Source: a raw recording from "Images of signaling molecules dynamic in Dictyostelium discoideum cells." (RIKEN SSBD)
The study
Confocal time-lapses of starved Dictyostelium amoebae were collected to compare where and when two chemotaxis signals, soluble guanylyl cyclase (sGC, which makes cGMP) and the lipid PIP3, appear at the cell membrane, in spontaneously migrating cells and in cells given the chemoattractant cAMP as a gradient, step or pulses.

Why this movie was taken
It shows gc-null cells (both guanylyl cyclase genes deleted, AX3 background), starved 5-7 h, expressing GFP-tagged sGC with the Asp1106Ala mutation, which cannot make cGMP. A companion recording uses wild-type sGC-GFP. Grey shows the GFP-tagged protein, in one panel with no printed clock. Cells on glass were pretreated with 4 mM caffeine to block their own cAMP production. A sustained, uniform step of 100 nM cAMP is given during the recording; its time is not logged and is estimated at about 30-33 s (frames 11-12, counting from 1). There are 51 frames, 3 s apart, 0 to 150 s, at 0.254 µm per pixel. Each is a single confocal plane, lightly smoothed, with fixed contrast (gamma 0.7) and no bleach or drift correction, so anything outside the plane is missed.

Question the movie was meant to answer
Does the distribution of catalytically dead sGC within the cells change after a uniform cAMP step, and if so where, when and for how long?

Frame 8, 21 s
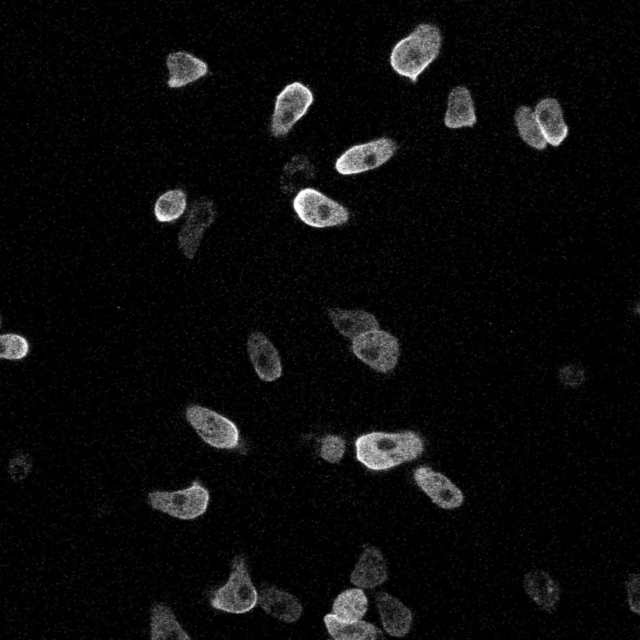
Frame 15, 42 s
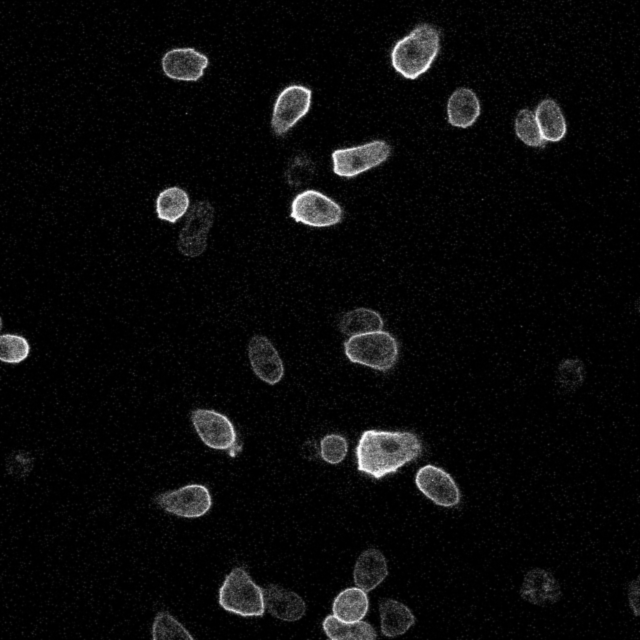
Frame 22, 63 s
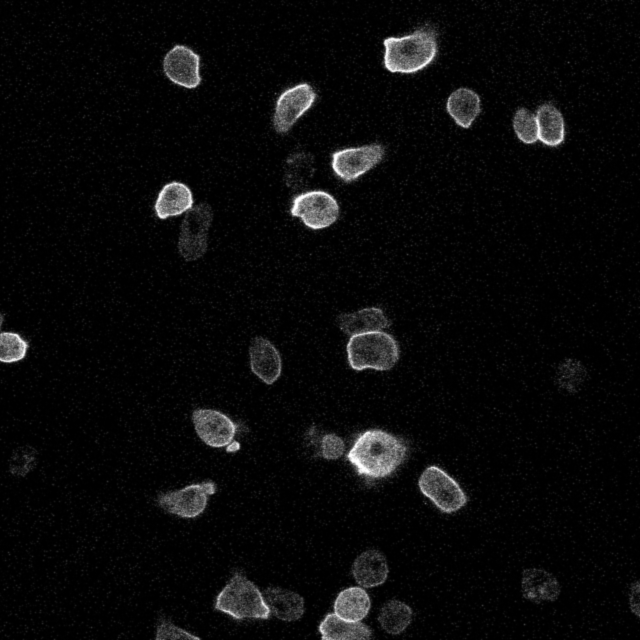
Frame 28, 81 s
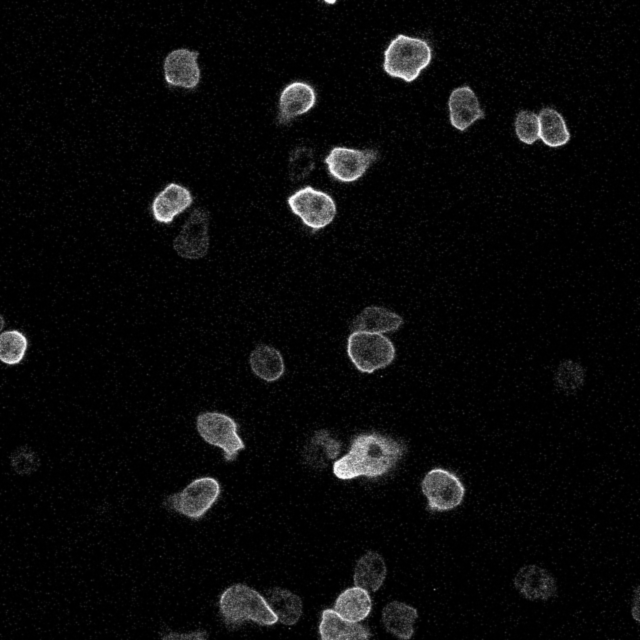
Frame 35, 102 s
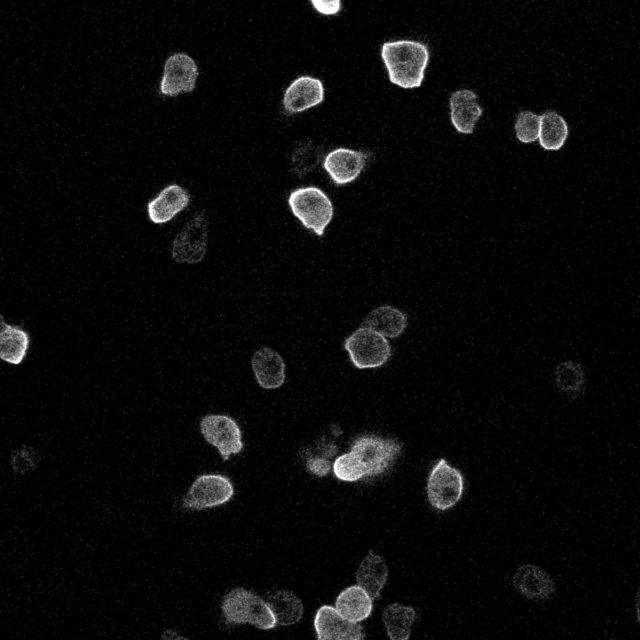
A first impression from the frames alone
Round, apolar cells may release sGC promptly, while protruding cells keep it. Seen: both round cells have little rim before the step, gain a sharp complete rim at about 36-45 s, and look mostly refilled with only a weak rim by about 51-63 s. Cells that turn angular and push out corners keep bright rims. Inference: the long tail of the population curve may come from secondary protrusions renewing binding sites on top of a first wave that adapts quickly even without cGMP. This would weaken the reading that missing cGMP directly delays release, since cell shape differs between the two recordings. It rests on two cells, and a higher or lower section through a round cell could also soften the rim.

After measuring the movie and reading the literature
Cell roundness does not clearly predict sGC release
Two round amoebae did lose the inactive signalling enzyme from their edge quickly after the attractant step, but across 21 cells neither roundness nor edge movement detectably predicted how long the enzyme stayed, although a weak effect cannot be ruled out.

The tests that could settle cause are missing: dead sGC in rounded cells, z-stacks, a second mutant movie, restored cGMP. What follows concerns association only, in 21 mutant and 11 wild-type cells.

Starved amoebae lacking both guanylyl cyclases but carrying catalytically dead, fluorescent sGC received a uniform cAMP step. The first reader saw two round cells gain and quickly lose a sharp rim, while angular cells kept theirs, and proposed that protrusions renew binding sites.

The two cells are real. The small one goes from rim/cytosol 1.01 to 1.86 to 1.12 by frames 17-20, at steady size and total, before leaving the plane after frame 21. The cluster cell goes 1.05, 1.67, 1.22, then regains rim to 1.55 as a crescent.

The generalisation was not found. Retention is unrelated to circularity (rho 0.02, interval -0.43 to 0.46) in any of five windows, or to edge movement (rho -0.14). Seven of the 10 rounder cells hold more than half of the response, against 5 of the other 11 (p 0.39). A weak relation remains possible: power is good only for rho of 0.6 or more, and the two round cells' circularity was set by hand.

Some measurements lean the reader's way. Protruding fraction has rho 0.29 with retention (p 0.30), and advancing sectors are slightly brighter than still ones (p 0.049). But that bias preceded the step, and still sectors also hold sGC above baseline.

Shape does not readily explain the slower mutant release. Wild-type cells are less round and more mobile, yet 10 of 11 keep less than 0.2 of the response, against 4 of 21 mutant cells. The gap persists in edge-speed-matched cells (p 0.0008). Shape-matching leaves 5 against 4 cells and p 0.063, so shape is not fully excluded. That missing cGMP causes the delay is inferred; day and cell state differ between single movies.

Imaging could contribute. One confocal plane misses anything above or below, and cells of different height are cut at different levels. Upper-field cells retain more than lower-field cells (0.72 vs 0.28, p 0.003, post hoc), and both round cells lie in the lower field. Averaging around the edge can also dilute local patches, although sector medians agreed.

What is left is a broad, graded spread of release without cGMP, with regain in 7 of 21 cells. Its cause is unknown. The nearest paper opened, a review, reports cortical, actin-associated sGC without release times; Ras work shows imperfect adaptation. The source paper was not found (record). The finding as stated scores low.

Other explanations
1. Shape and protrusion set release (the reader's view). For: 2 of 2 round cells; weak sector bias (p 0.049); protruding fraction rho 0.29; shape-matched comparison not significant (p 0.063). Against: no relation in 21 cells, rounded holders, protruding early releasers, full release in mobile wild-type cells. About 0.1 as main cause; a weak contribution is not excluded.

2. Position or imaging plane. Upper-field retention 0.72 (11 cells) vs lower-field 0.28 (10 cells), p 0.003, post hoc; continuous rho -0.42, p 0.057. Both round cells lie in the lower field. Tilt, cAMP delivery or crowding could produce this. About 0.3 as contributor; untestable in one plane.

3. Focus artefact in the round cells. Against: steady size and total through frame 19 (small cell) and throughout (cluster cell), a check. For: the small cell leaves the plane after frame 21. About 0.1 for the early loss.

4. Small or unhealthy cell. Possible for the small cell, but section area does not predict retention (rho -0.09).

5. Expression level. Initial cytosol vs retention rho -0.11, p 0.64; but brighter cells refilled their cytosol somewhat more (rho 0.45, p 0.04, one of many tests). Weak.

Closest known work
Nearest opened: PMC11988041 (passages), review. sGC is mostly cytosolic with a cortical fraction, its N-terminal region associates with cortical F-actin, it moves to the anterior cortex, and it has a role independent of cyclase activity (citing Veltman 2005, 2006). Same protein and site; no per-cell release times or shape analysis in the passages read. Veltman 2005 (tried as PMC1142439) is not in the collection; Veltman 2006 was not found; neither was read.

PMC4859573 (passages), model compared with Ras data in latrunculin-treated cells: fast peak, gradual and imperfect return under uniform cAMP; a second localized phase in gradients. Same logic; differs in reporter and does not concern cGMP.

PMC6432713 (abstract only): Ras excitability breaks symmetry. Related to later crescents; no step.

Left as new: only the cell-to-cell spread of dead-sGC release and regain, from one movie, which the unread primary papers may already show.

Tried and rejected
Automatic segmentation merged touching cells. The two round cells were re-measured by circle fits without contact sectors; fragments 31, 42 and 81 and dim cells 9 and 22 were dropped; cell 82 is still outlined with its neighbour and cell 27 touches the round cell. Rim as angular mean and as sector median both gave no shape relation; nor did pre-step eccentricity, solidity, area, expression or rim asymmetry. Rank partial correlation with circularity given field position was -0.03. The two release measures disagree for cell 32 (half-release 51 s but retention 0.72, because it regains rim). A weak onset trend with height (rho -0.45, p 0.04) could come from raster scanning. Wild-type track 41, with almost no response, was in a check but left out of; the result stands either way. An earlier wording, that the wild-type movie is decisive, was withdrawn after the shape-matched test (p 0.063).

